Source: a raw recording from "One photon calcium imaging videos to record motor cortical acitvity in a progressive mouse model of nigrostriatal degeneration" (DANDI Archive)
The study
The authors image primary motor cortex (M1) repeatedly, at several ages, in MitoPark mice, a model of progressive nigrostriatal dopamine neuron loss, and in controls during a reach-to-grasp task. They ask how cortical activity and skilled movement relate to declining striatal dopamine.

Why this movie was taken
It is one of many recordings in that longitudinal collection, not chosen for its content. It shows control mouse ncb2065 at the 18-week age point, freely moving; no reach times are given. Virally delivered CaMKII-GCaMP6f (brighter when calcium rises) labels excitatory neurons, listed as layer 5 corticospinal cells, seen from the side through a prism lens with a head-mounted one-photon microscope at 20 Hz. Left: fluorescence with out-of-focus glow; vessels look dark. Right: local dF/F, with a 25 px blur subtracted to remove field-wide changes and each pixel zeroed at its 25th percentile (black -0.3%, white +3.6%); active neurons appear as bright spots, but vessel edges can show with motion or width changes. The clip is an excerpt, 0 to 59.45 s, 171 frames, each averaging 7 raw frames (about 0.35 s), so brief events are blurred. No motion or bleaching correction was applied here. Scale not recorded; the view may be rotated or mirrored.

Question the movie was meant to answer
Which cells in this control M1 field change in calcium during the session, when, and how are these changes distributed in space and time?

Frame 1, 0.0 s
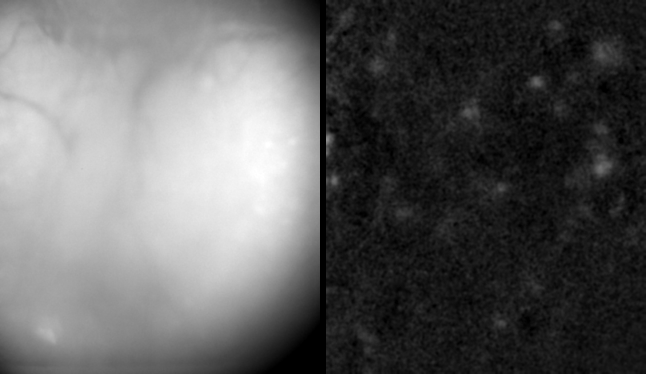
Pyramidal neurons of primary motor cortex are at work here. These cells, listed as layer 5 corticospinal, integrate input from cortex and thalamus and send motor commands to the spinal cord. When one fires a burst, calcium enters through voltage-gated channels and GCaMP6f brightens; the signal then fades over hundreds of milliseconds as calcium is cleared, so it reports spiking only indirectly. In other work, dopamine tunes motor cortex both directly and through basal ganglia loops (PMC8525657). This control animal, with no modelled dopamine loss, shows which cells are active and when in the comparison state. Without reach times, no event can be assigned to a movement.

At the start, activity is sparse and modest. About a dozen compact spots, plausibly cell bodies, stand above their own baselines while most of the field is quiet. The strongest is cut off by the vessel-side margin; most others lie scattered on the side away from the large vessels, with no single active cluster. One frame cannot show whether their calcium is rising or falling. Diffuse glow from out-of-focus tissue dilutes each cell's signal, so small values need not mean weak firing. The bright patch near the opposite margin shows only a faint dF/F signal, so its brightness probably reflects strong indicator expression or resting calcium rather than a current burst.

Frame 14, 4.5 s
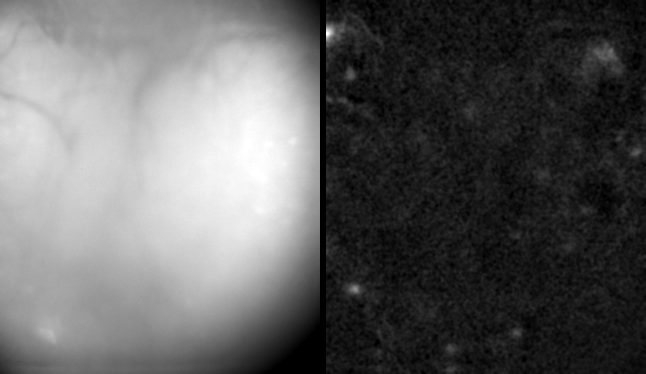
A loose group of excitatory neurons on the side away from the large vessels passes through a brief active phase, then quiets as other cells take over. Onsets are staggered: two cells absent or faint at the start brighten within 0.7 s, a close neighbour of one peaks at about 2 s, and a cell that was strong at 0.0 s is already fading by then. The strongest early event is on the other side: a source cut by the vessel-side margin flares at 0.3-1.0 s, clear in the fluorescence too, and has largely faded by 1.8 s, as a short burst would. Most of the far-side group is dim by 3-4 s, leaving only a diffuse glow, perhaps out-of-focus cells or neuropil. At 4.5 s a few other cells toward the opposite and lower margins are active instead.

Several far-side signals last 2-3 s, longer than GCaMP6f usually takes to decay after a short burst, so these cells probably kept firing. The overlap could reflect shared input, but one episode cannot show that. Vessel outlines also appear at about 2 s and 4.5 s, suggesting slight motion or a width change, so the bright spot beside them is not safely a neuron.

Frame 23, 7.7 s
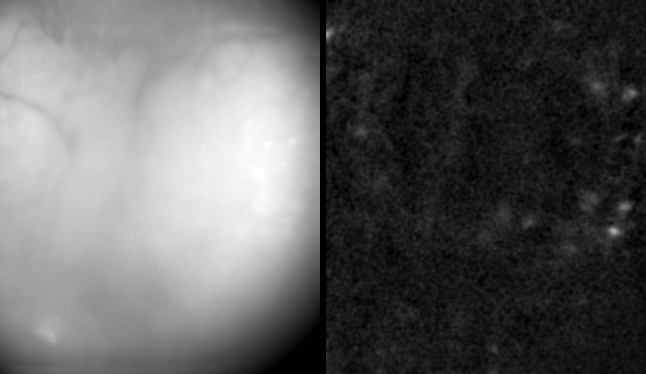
Activity passes between small sets of excitatory neurons, with no field-wide burst. The cell near the lower margin on the vessel side peaks at about 4.9 s and is nearly gone by 6.3 s, while several cells along the lower margin stay active to about 6.6 s and then fade. On the side away from the large vessels, a marginal cell brightens by 5.6 s and remains strong for about 1 s. A close pair above it rises at 6.6 s and is fading by 7.7 s, when a cluster lower on that side lights up.

So that side is recruited again, but largely in sequence. Neighbours rising together probably share input, while the staggering argues against one common drive to all; this cannot show that one set triggers the next. The marginal cell's second-long signal suggests repeated spiking, though indicator decay contributes. Streaky dark-and-bright edges around it at 7.7 s suggest slight tissue motion, so small changes there are uncertain.

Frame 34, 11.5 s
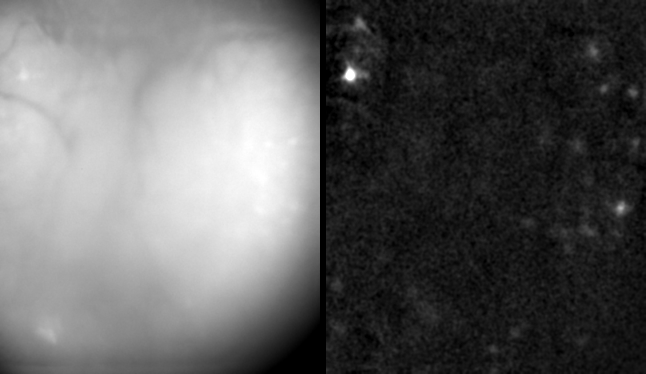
Two neighbouring sources among the large vessels, probably excitatory neurons, now join in, so strong activity is no longer confined to the opposite side. Both switch on between 7.7 and 8.4 s, stay bright to 9.1 s and decline until 10.8 s; by 11.5 s one flares again, clearly visible in the fluorescence too, while its partner stays dim. The shared onset fits common input, but the second event shows that they can respond independently and are probably separate cells. Their decline over more than a second suggests continued, weakening firing rather than one short burst. Faint vessel edges nearby suggest some motion, which alone would not readily explain so compact and unequal a flare.

On the far side, the lower cluster changes membership: one cell peaks near 8.4 s, several are active together at 9.8-10.1 s alongside a marginal cell higher up, and by 11.5 s a different cluster member dominates. Repeated recruitment with changing partners suggests partly shared, cell-specific drive.

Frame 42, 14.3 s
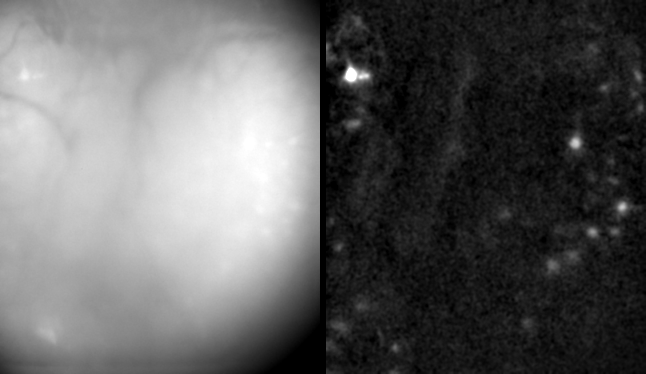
One neuron among the large vessels probably keeps firing while the far-side cluster is recruited step by step. That neuron stays bright throughout, far longer than GCaMP6f takes to decay after one burst. It weakens around 12.9-14.0 s, then strengthens at 14.3 s as its partner also brightens. This renewed pairing supports partly shared input on top of independent firing, although the display clips the stronger cell's peak.

On the far side, the previously dominant cell remains active through a lull at 11.9 s. A close neighbour joins by 12.6 s, others by 12.9-13.3 s, and a row of cells farther down is clearer by 14.0 s. A separate cell higher up rises at 14.0 s and is strong at 14.3 s. Onsets spread over nearly 2 s fit building, cell-specific drive better than one synchronous input; they do not show spread from cell to cell.

Vessel outlines at 12.6 and 14.0-14.3 s suggest motion or width changes, so the new elongated spot below the vessel-side pair is uncertain.

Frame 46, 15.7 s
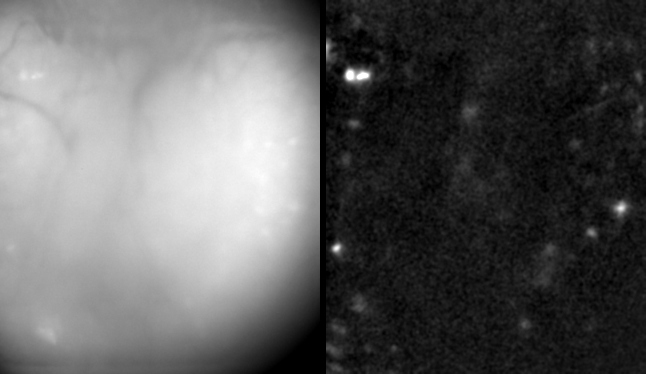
The vessel-side pair moves from unequal to joint activity while the far-side cluster quiets down to a few persistent cells. The weaker partner strengthens to 15.0 s and stays strong to 15.7 s, whereas the first neuron weakens by about a third. This opposite trend again fits separate cells with overlapping input. Farther down the vessel-side margin, a barely active cell rises at 15.4 s and is bright by 15.7 s, visible in the fluorescence too, so it probably began a new burst of its own.

On the far side, the separate upper cell fades steadily to near baseline over about 1.4 s, as calcium clearance after a brief burst would predict. One cluster cell stays strong while most neighbours dim, suggesting continued firing.

The elongated spot below the pair peaks at 14.7-15.0 s and then fades over about a second. Displacements of similar size at 12.6 and 13.6 s produced no such spot, so a brief burst in a neuron is now likelier than an edge effect. Broad, faint patches along the central vessel may be vascular changes or out-of-focus cells.

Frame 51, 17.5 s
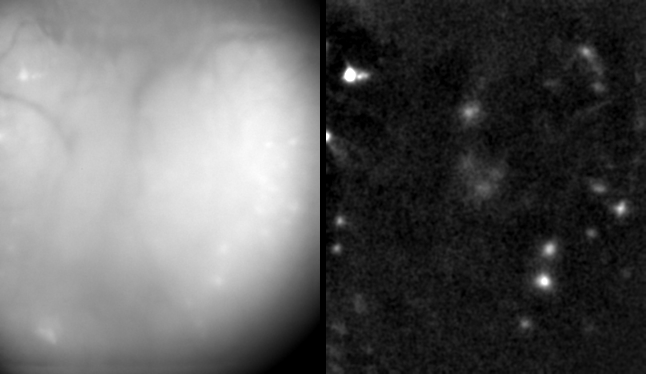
Excitatory activity reaches its widest spread so far, and two neighbouring neurons low on the far side build up together. The pair emerges from faint glow at 15.7 s and climbs until 17.5 s, the lower cell rising more steeply and becoming visible in the fluorescence. GCaMP6f responds to a single burst within a few hundred milliseconds, so this slow ramp suggests sustained or increasing firing, probably with shared input. The persistent cluster cell above them strengthens to 16.8 s and then eases, and a cell below them peaks at about 16.1-16.4 s and fades, so not all neighbours follow the pair's course.

Among the large vessels, the first neuron flares to 16.8 s and stays strong as its partner weakens, reversing their earlier trend. Farther down, the marginal cell's burst decays as another cell just above it appears by 17.1 s; higher on that margin, a third source switches on abruptly at 17.5 s.

The central patches brighten steadily and become more rounded, favouring out-of-focus cells, though slow vascular change remains possible. The curved signal appearing high on the far side at 16.8 s may combine cells with a vessel edge.

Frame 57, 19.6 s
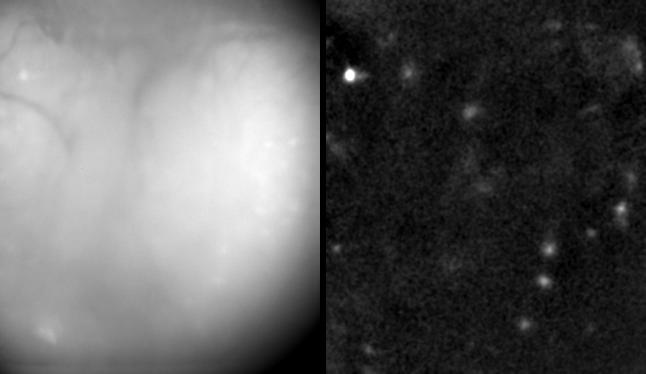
The first vessel-side neuron gives its strongest flare so far, and then most active excitatory neurons wind down with few new ones replacing them. Its fluorescence climbs again from 17.5 to 18.2 s, on top of activity that had not ended, and falls by almost half by 19.6 s while still bright; repeated bouts of firing explain this better than one burst. In the low far-side pair, the lower cell weakens from about 17.8 s while the upper one holds until about 18.2 s, then both dim gradually and remain visible at 19.6 s. That is slower than GCaMP6f decay after one burst, so firing probably tapers rather than stops; the unequal timing fits overlapping but not identical input. The cell below them dims, then recovers by 19.6 s, opposite to the pair.

On the vessel-side margin, the lower of two neighbours flares again to 18.2 s and fades as the one above disappears; the abrupt source higher up falls to a trace by 19.6 s. A new, weak source nearer the centre rises from 19.2 s.

The central patches fade together after 17.8 s, which suits out-of-focus cells or slow vascular change. The broad glow emerging at the upper far margin is similarly ambiguous.

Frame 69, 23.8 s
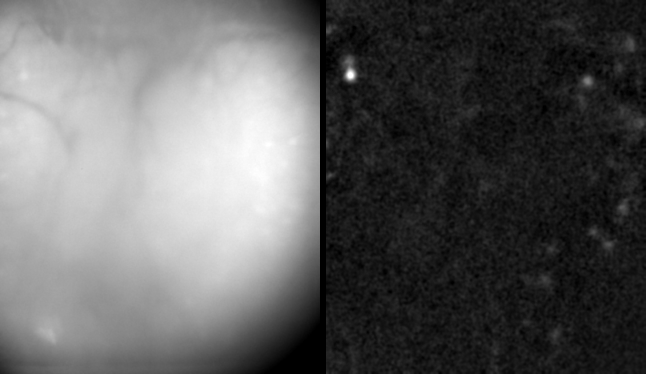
The excitatory population settles into its quietest state so far, while one neuron among the large vessels resumes strong firing. In the low far-side group, the pair and the cell below fade over several seconds, leaving only traces by 23.1-23.8 s; the persistent cluster cell above also declines but stays visible. This slow fall fits waning drive and tapering firing, not simply indicator clearance after one burst.

The vessel-side neuron weakens to a minimum near 21.7 s, then rebounds by 22.4-23.1 s as the far side quiets, so its drive is at least partly separate. A source just above it appears at 23.8 s. Farther down, a marginal cell switches on abruptly by 21.0 s and fades over about 2 s.

The upper far-margin glow broadens at 21.7 s, then shrinks to a compact spot, perhaps a neuron; a separate compact cell nearby appears at 23.8 s. The lower central patch briefly recovers at 22.4 s while the upper one fades, weakening the case for one shared vascular change. Vessel outlines at 22.4-23.1 s again suggest slight motion.

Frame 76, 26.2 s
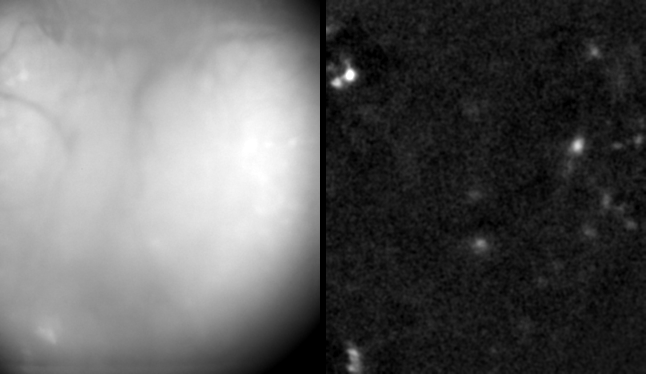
The quiet spell ends in several places at once, most clearly among the large vessels, where a tight group of probable neurons takes turns firing. The source above the first neuron brightens by 24.1 s, matches it at 24.5 s as the first weakens, then fades. A marginal neighbour is strongest at 25.5 s and a lower one joins at 25.9 s; by 26.2 s the first flares again while the lower one stays bright and the marginal one dims. Such rapid exchanges suggest partly independent inputs within a small neighbourhood, although scattered light may mix adjacent signals.

A central cell emerges at 25.2 s and strengthens, becoming faintly visible in the fluorescence; its soft outline suggests it is out of focus. On the far side, where the low group has dimmed, the upper cell that fired near 14 s returns at 25.9 s and is strong by 26.2 s, with another higher up. The elongated signal at the lower vessel-side margin builds from 24.1 s, in the fluorescence as well. Its stacked parts rise together, and other cells at this margin are doubled in the same way, so it is probably one source with its reflection rather than several cells.

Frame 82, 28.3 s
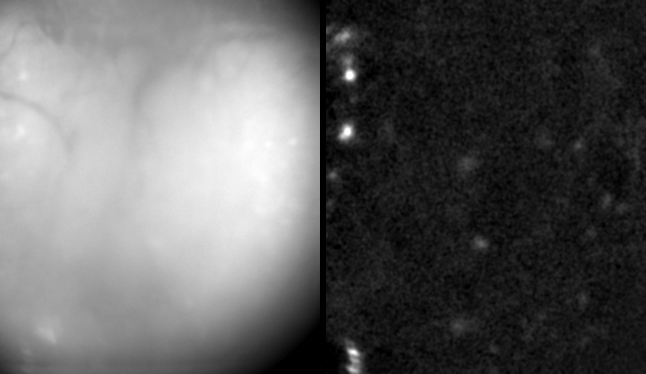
Excitatory activity shifts toward the vessel side as the far side quiets. The first vessel-side neuron fires hardest from 26.6 to 27.3 s, then eases while staying bright. Its lower neighbour fades by 28.0 s, the source above gains strength by 27.3 s, and a weak source just below comes and goes. Farther along that side, another cell rises from a trace at 27.6 s to a strong signal by 28.0-28.3 s and appears in the fluorescence, fitting a new burst rather than motion alone. Its rise while the first neuron declines again suggests partly separate drive, with no sign of a common onset.

The strong far-side cell dims throughout to near baseline by 28.3 s, as expected when firing stops or tapers and calcium clears. The central cell strengthens to 27.3 s and then eases, so it probably keeps firing. Softer spots above and below it emerge from about 27.6 s, perhaps out-of-focus cells. The lower-margin source has climbed for 4 s to its brightest yet, with its stacked parts in step; so slow a rise suggests sustained firing or gradual calcium build-up in one cell, mirrored at the margin.

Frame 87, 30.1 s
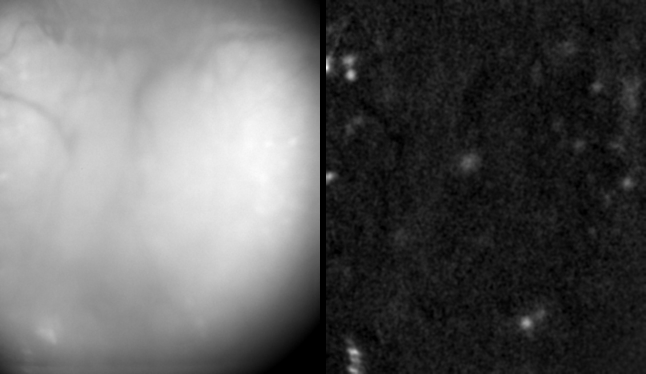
Several excitatory neurons on both sides of the field switch on within about 0.7 s, a more coordinated change than the recent vessel-side exchanges. An upper far-side cell emerges diffusely at 28.7 s. By 29.0 s it is compact, and a far-margin cell, a low far-side cell and the source just above the first vessel-side neuron have also brightened. This near-coincidence could reflect a brief shared drive, but their later courses differ: the upper far-side cell fades, while the low one peaks near 29.4-29.7 s with a fainter neighbour.

The first vessel-side neuron weakens as the source above overtakes it, then both dim. The lower vessel-side cell decays within about 0.7 s, exposing a separate neighbour, and both are faint by 30.1 s. New edge sources appear at 29.7 and 30.1 s; vessel outlines nearby make the first less certain.

The central cell fades towards baseline, whereas the soft spot above it strengthens and the one below disappears, favouring separate out-of-focus cells over one shared vascular change.

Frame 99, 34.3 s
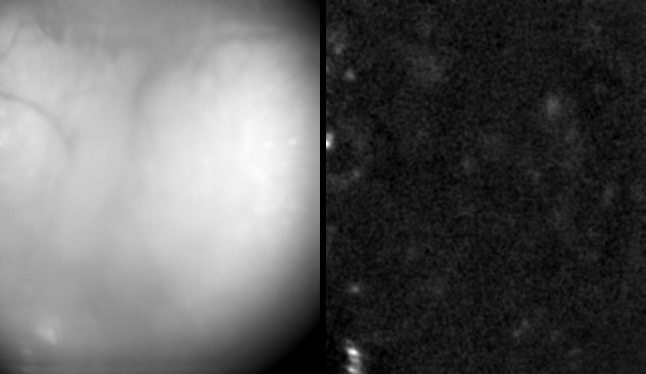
The excitatory population falls into a quiet spell deeper than the one near 23.8 s, because this time the vessel-side neurons quiet too. The first vessel-side neuron and the source above it fade to near baseline by 33.6 s; only the first shows a weak return at 34.3 s. Over the same period the low far-side cell, its fainter neighbour and the soft central source dim over about 3 s, longer than clearance after one burst would take. Firing therefore probably tapers across the field as shared drive wanes, though the fades are not simultaneous.

A few cells break the lull separately. Two upper far-side spots appear briefly at 32.9 s, and a softer source emerges there at 34.3 s. A vessel-side edge source fires near 32.2 s, almost disappears by 33.6 s and returns by 34.3 s; the faint arc around it is probably scattered light shaped by background subtraction.

The lower-margin source escapes the lull, brightening again from 31.5 to 34.3 s. The bright patch close beside it does not change, so a lasting tissue shift is unlikely; prolonged firing or slowly cleared calcium in that one cell fits better.

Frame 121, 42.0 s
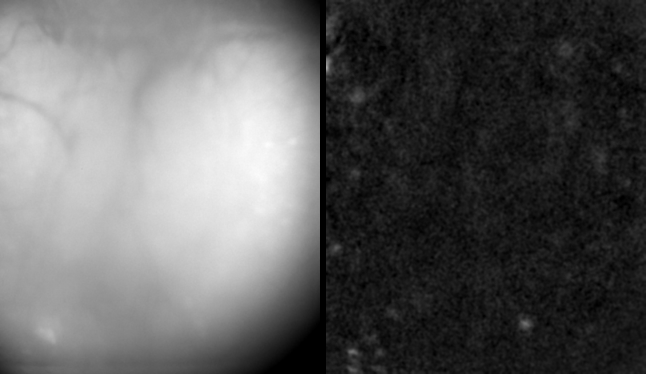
The lull breaks in a small group of probable neurons at the upper vessel side, then excitatory activity sinks again. The first vessel-side neuron flares at 35.0 s and is already weakening by 35.7 s, when a neighbour at the margin above it becomes strong. That neighbour stays strong to 38.1 s, and the source between the two joins by 37.1 s and peaks at 37.4 s. Overlapping onsets fit shared input, but the different courses suggest separate drive. The group is dim by 39.5 s. Holding signal for over 2 s needs repeated firing, since GCaMP6f clears faster after one burst.

Far-side cells are recruited weakly and in turn: scattered spots at 35.7-38.1 s and two near the far margin at 40.2-40.9 s, both gone by 42.0 s. Low on that side, a cell not in the earlier pair is active to about 37.4 s, and the pair's brighter member then returns alone from 41.3 s, suggesting partly independent drive.

The lower-margin source dims gradually to about a third of its peak by 42.0 s but is still present. Vessel edges at 39.5 and 42.0 s suggest slight motion, which does not account for so slow a decline.

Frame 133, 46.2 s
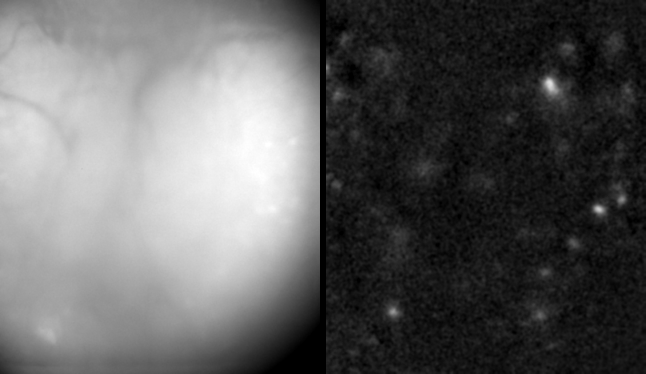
The excitatory population leaves its quiet state mainly on the far side, while the upper vessel-side neurons that led the last recovery stay weak. An upper far-side cell emerges at 42.7 s, peaks at 43.4 s, dims by 44.8 s, then rebounds strongly by 46.2 s, so it probably fired in two bouts. The streak below it at 43.4 s could be a dendrite, out-of-focus cells or an edge effect.

Near the far margin, three neighbours take over in turn: one is strong at 43.4 s, the next peaks at 44.8 s, and a third appears then and dominates at 46.2 s, visible in the fluorescence too. Their overlap fits shared input with cell-specific timing, but does not show one exciting the next. Recruitment is not purely local: two sources cut by the vessel-side margin flare strongly, one at 43.4 s and another at 44.1 s, and a low vessel-side cell builds from 44.1 s.

The lower-margin source nearly disappears by 45.5 s, ending a signal that lasted about 20 s.

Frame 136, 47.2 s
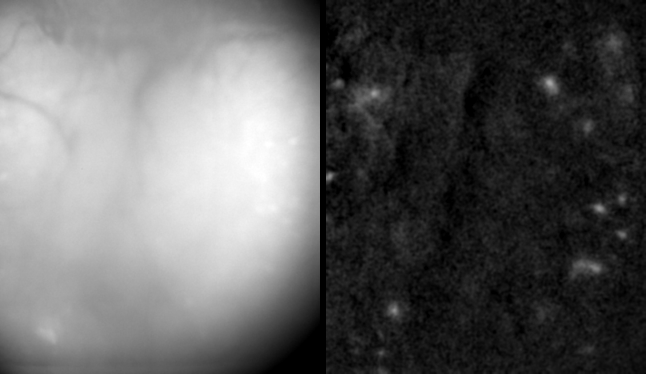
Activity in the excitatory population passes to new cells while the previous leaders ease off. The upper far-side cell declines gradually from 46.5 s and the dominant far-margin cell weakens too, yet both remain visible, as expected when firing tapers and calcium clears. Two fainter cells below them lose their signals by 46.9 s, just as another far-margin cell appears. Lower on that side, an elongated signal grows from a trace at 46.9 s to strong at 47.2 s, probably two or more adjacent neurons recruited together, though a single cell with a dendrite is possible.

On the vessel-side margin, a source switches on abruptly at 46.5 s, appears in the fluorescence too, and fades by 47.2 s, fitting a short burst. The low vessel-side cell stays active.

An upper vessel-side spot within diffuse glow emerges at 47.2 s. It may mark renewed firing there, but the central and nearby vessel outlines appear simultaneously, so tissue motion or vessel-width change probably contributes to the glow.

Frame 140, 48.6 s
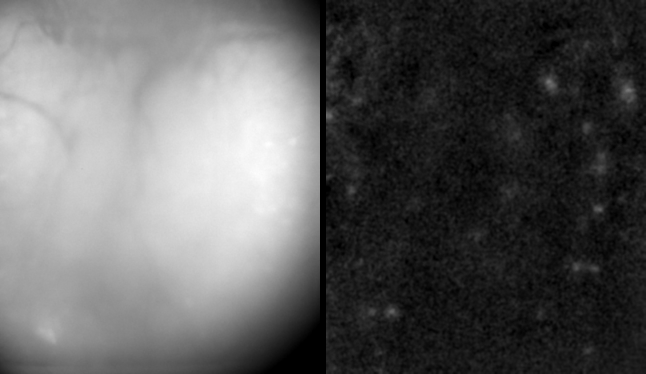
The excitatory population quiets again, with a few cells replacing those that fade. The elongated low far-side signal peaks at 47.6 s and then dims, separating into two spots whose relative brightness changes by 48.6 s. This favours two neighbouring neurons with shared input over one cell and its dendrite. Two of the three small far-margin sources above them fade by 48.3 s while the third persists weakly, so their firing does not end together.

Near the upper far margin, a cell emerges from diffuse glow, becomes strong by 47.9 s and holds its signal as the glow above it fades. A softer source appears lower on that side at 48.6 s. The low vessel-side cell dims to 48.3 s and then holds at that level as a fainter neighbour appears briefly; its signal does not clearly rise again, so the two show no common renewal.

The upper vessel-side spot vanishes by 47.6 s, leaving curved vessel outlines that disappear by 47.9 s. Motion or vessel-width change therefore explains much of that glow, and renewed firing there remains unproven.

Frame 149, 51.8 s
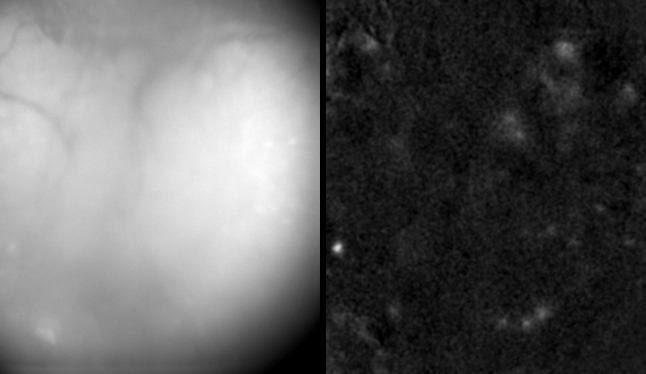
Excitatory activity moves to new cells again, this time at several separate sites. On the upper far side, the cell that was fading gains an active neighbour by 49.7 s. The two stay bright within shared glow to 51.1 s, then sink to a diffuse patch by 51.8 s as a compact cell above them emerges. Vessel outlines at 49.7 s suggest motion, but the pair outlasts them, so firing with overlapping input is likelier. Several smaller far-margin signals fade around that moment, so the timing of their loss is less certain.

The soft central source builds over about 2 s and resolves into two spots by 51.1 s, probably out-of-focus neurons with rising, sustained firing. Low on the far side, the two neighbours active together near 30 s return in the opposite order: the fainter one leads at 50.4 s and the other joins by 51.8 s, with a weak third cell beside them. In contrast, the vessel-side margin cell that burst near 16-18 s switches on by 50.7 s, strengthens quickly and shows in the fluorescence, fitting another vigorous burst. These differing time courses argue against one common drive. The new upper vessel-side signal has edge-like streaks, so renewed firing there remains uncertain.

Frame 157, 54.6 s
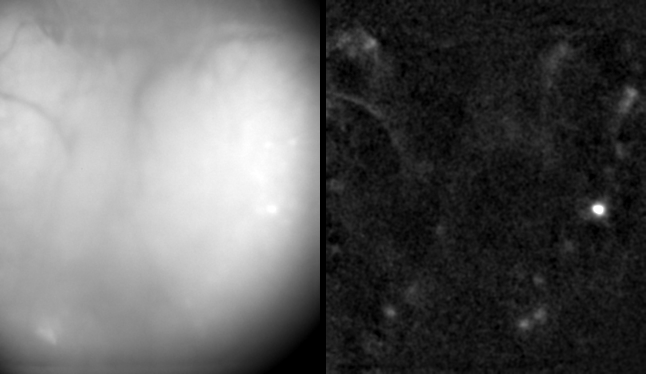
One far-margin excitatory neuron, the same one that dominated at 46.2 s, enters a stronger, sustained bout of firing. Its signal is a trace at 51.8 s, strong by 52.5-52.8 s, and larger still at 54.2-54.6 s, when it stands out in the fluorescence. A rise lasting over 2 s needs repeated spiking, since one burst would already be fading. At first it has company: a short chain of sources just above it appears by 52.8 s, peaks near 53.2-53.5 s and is almost gone by 54.6 s, and the low far-side pair strengthens to 53-54 s before easing. The close onsets fit shared input, but the opposite outcomes suggest separate neurons, with only one still strongly driven; the faint link in the chain could be a process or scattered light.

The vessel-side margin cell fades within about 1 s, as calcium clearance after a short burst predicts, while the soft central pair dims more slowly. A curved vessel outline emerges by 54.2 s, so the streaky upper far-side glow and the new elongated source near the far margin may partly reflect motion.

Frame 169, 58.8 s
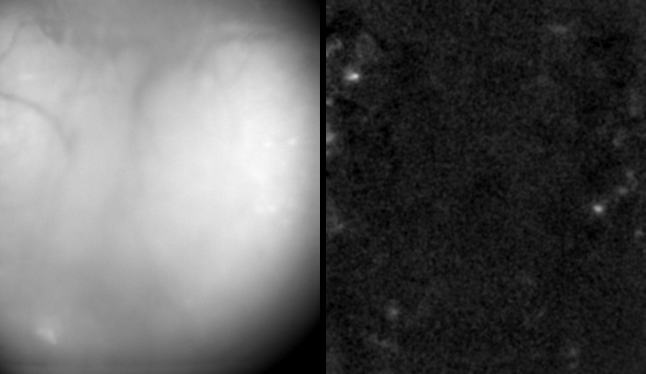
The excitatory population drifts back towards quiet, while a neuron on the upper vessel side becomes active again near the end of the clip. The dominant far-margin cell declines progressively over about 4 s yet remains visible at 58.8 s. GCaMP6f clears faster than that after one burst, so its firing probably tapers rather than stops. The chain above it reappears faintly at 58.8 s as the cell weakens, again suggesting separate neurons with partly shared input.

On the upper vessel side, compact spots strengthen within the glow at 55.3-56.0 s, when the curved vessel outline is weakening or gone, so firing probably contributes. They fade by 56.7 s, and a cell just below grows from a trace at 57.7 s to strong by 58.8 s. It lies at the position of the first vessel-side neuron, silent for about 18 s, which has therefore probably resumed firing; vessel outlines nearby have weakened by then and do not explain it.

Low on the vessel side, a cell and its neighbour are active together to 56.7 s, then both weaken; the lower far-side pair dims too. Activity therefore remains sparse and locally staggered, with no field-wide burst.

